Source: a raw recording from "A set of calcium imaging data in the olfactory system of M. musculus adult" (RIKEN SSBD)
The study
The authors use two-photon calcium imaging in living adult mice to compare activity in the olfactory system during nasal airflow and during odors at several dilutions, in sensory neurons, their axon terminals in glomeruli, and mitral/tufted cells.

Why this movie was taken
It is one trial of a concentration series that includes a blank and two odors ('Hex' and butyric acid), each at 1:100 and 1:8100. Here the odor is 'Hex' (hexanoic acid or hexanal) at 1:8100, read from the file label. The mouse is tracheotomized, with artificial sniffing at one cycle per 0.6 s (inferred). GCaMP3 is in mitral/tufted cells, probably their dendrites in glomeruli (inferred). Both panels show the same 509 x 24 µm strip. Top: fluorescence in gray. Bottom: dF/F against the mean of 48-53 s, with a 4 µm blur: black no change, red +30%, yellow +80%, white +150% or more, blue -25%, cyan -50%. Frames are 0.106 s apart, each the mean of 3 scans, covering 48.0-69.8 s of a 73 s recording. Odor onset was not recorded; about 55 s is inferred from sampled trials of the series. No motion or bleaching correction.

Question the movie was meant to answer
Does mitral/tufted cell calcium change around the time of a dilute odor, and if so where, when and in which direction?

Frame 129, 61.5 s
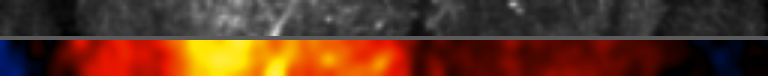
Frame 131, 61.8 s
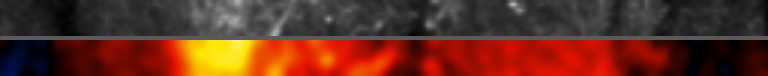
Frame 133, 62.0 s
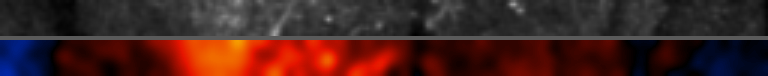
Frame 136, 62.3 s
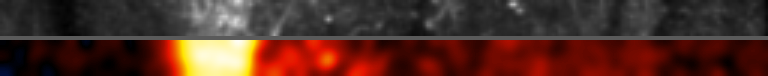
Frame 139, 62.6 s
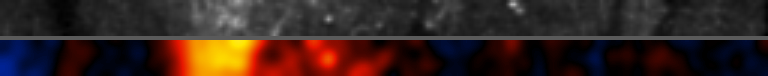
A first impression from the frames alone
One glomerulus keeps bursting with each sniff after its neighbors stop, and its second burst after their collapse is larger than the first. Seen: both flanks collapse by 61.5-61.8 s. The band then peaks near 93% at 61.7 s, falls to about 47% at 62.0 s, and rebounds to about 130% at 62.3 and 62.9 s. It continues every 0.6 s, declining slowly to about 60% at 69.4 s. Fading odor alone predicts a steady decline, not a larger later burst. Inference: a change in odor delivery at valve closure, relief from lateral or presynaptic inhibition once the neighbors fall silent, or an offset response on top of lingering odor bound in the mucus. The renewed bursts show that the persistence is re-driven by airflow and is not just slow calcium clearance.

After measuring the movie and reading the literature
One glomerulus keeps bursting, after one weak sniff
In one mouse, around the time a smell was probably switched off, one small unit of the olfactory bulb kept responding to every sniff for about eight more seconds while its two neighbors fell silent, but one early sniff gave only about half the expected response, in both of the two trials of this odor that were opened.

What is missing comes first: there is no odor or airflow record, no sensory-terminal imaging and no drug test, so offset time is inferred and every cause below is untested. What is seen comes from one glomerulus in one mouse: 2 of 2 Hex trials, 0 of 3 others.

A narrow band responds strongly to 'Hex' and, unlike the glomeruli on either side, goes on responding after their response ends. The reader's numbers are right. The framing needs a change. With the gray panel linearized and calcium decay removed, drive per sniff runs 160, 152, 164, 70, 149, 137, 118 and down. The 70 is one weak sniff between strong ones. The decay of the later sniffs, extrapolated back, predicts 155 there and 143 for the next, so the 'larger second burst' is close to the ordinary tail and the event is the gap before it.

The gap is the lowest of 21 sniffs in each Hex trial when each sniff is compared with the two beside it: 0.41, and 0.52 at 1:100 (next lowest 0.93 and 0.83). Raw peak heights agree. Frame averaging, sampling and the phase shift, simulated, give no less than 0.88 near offset. Motion, clipping and bleed-through do not explain it.

That activity is modulated at each sniff is shown: deep modulation at 0.6 s. Whether residual odor or plain airflow drives it is not shown; the blank gives only weak responses here.

Simple release from inhibition fits poorly: band drive rises while the neighbors are collapsing, but halves when they are silent. I favor, at about 40%, lingering odor on a sensitive glomerulus with a one-sniff undershoot at the step-down. The band responds first at onset and its phase falls back by about 60 ms after offset.

Several results go against this. Responses to 1:100 and 1:8100 are nearly equal, so dose is uncertain. Drive rises just before the gap. The same band is excited mainly after offset in butyrate 1:100, which favors a separate OFF response. The third region also dips at about this sniff in butyrate 1:8100 and Hex 1:100, and the far region is slightly low in three trials, so a delivery or airflow transient remains open.

Off-responses of mitral cells are known (nearest opened paper PMC4219419). Left as new is the one-sniff gap. The probable source paper could not be read; its Fig. 6 or S6 may show this trace.

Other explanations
1. A separate OFF response starting one to two sniffs after the ON response ends (28%). For: band and right glomerulus rise after offset in Bua 1:100; later phase after offset. Against: in Hex the next sniff already lies on the tail, so a hand-over is not required.
2. Valve-closure airflow or delivery transient (22%). Cannot be excluded without records. For: timing at the presumed closure; third-region peaks alternate 18, 10, 14 in Bua 1:8100 at 61.22, 61.81, 62.40 s, and its rise goes 15, 7, 14 in Hex 1:100; the far region's ratio is below 1 in both Hex trials and the blank (0.87, 0.72, 0.63). Against: the third region's rise shows no dip in the main movie (1.37 of the next four) or blank (1.01); Bua 1:100 left and third regions pass through closure smoothly.
3. Release from lateral or presynaptic inhibition as main cause (10%). For: band drive rises on the sniff when the neighbors fall to about 35-70% of their drive. Against: it halves when they are silent, and the 'rebound' only equals the tail. Neighbor causality is untested.
4. Slow clearance, motion, clipping, splicing, frame averaging or sampling beat: not supported.

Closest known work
Nearest opened: PMC4219419 (passages). Mitral cells occasionally show off-responses; tufted cells have fast on/off kinetics and no off-responses in almost 1000 pairs. Same: mitral output after odor. Left as new: a sniff-resolved tail in one glomerulus with one weak sniff, in two trials.
PMC3578271 (opened, passages): juxtaglomerular OFF responses at odor offset; other cell class, transient.
PMC8127944 (opened, passages): analyzes 1 s after a plume because inhibition can give rebound excitation in tufted cells, citing Cavarretta 2018 (not opened); no isolated weak sniff in the passages.
PMC3610170 (opened, passages): M/T imaging in which apparent offset responses can come from sniff bursts; here the sniff period stays 0.6 s.
PMC7378796 and PMC8578712 (opened, passages): sniff-locked M/T signals and glomerular circuits; no post-offset dip in the passages.
PMC3761593 (Patterson et al. 2013): could not be opened. The title, seen at a check, ends 'persist as an odor afterimage', so persistence itself is probably known.

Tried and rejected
- Color clipping: avoided with linearized gray.
- Motion, duplicated frames: none that matter.
- Calcium carry-over: removed with 0.25-0.5 s decay; the dip stays, and is also the lowest ratio in raw peak heights.
- Fixed windows and the phase shift: trough-to-trough windows give the same dip.
- Three-scan averaging and 0.106 s sampling: simulated; cannot make it near offset (lowest 0.88). The lowest ratio anywhere in the simulated trials was 0.72, still above 0.41 and 0.52.
- The excerpt (48.0-69.8 s of 73 s) hides the end of the tail but cannot create an interior dip.
- Bleed from the right neighbor: 10% subtraction leaves the dip.
- Airflow failure shared by all regions: not consistent, but mixed, so kept as a rival.
- Rebound above expectation: rejected; 149 against 143, 128 against 125.
- Fit z of -22 and -5: from residuals of two trials, not P values; in Hex 1:100 the scatter is larger.
- Bua 1:100 was aligned one sniff early; its peaks were remeasured in a check.

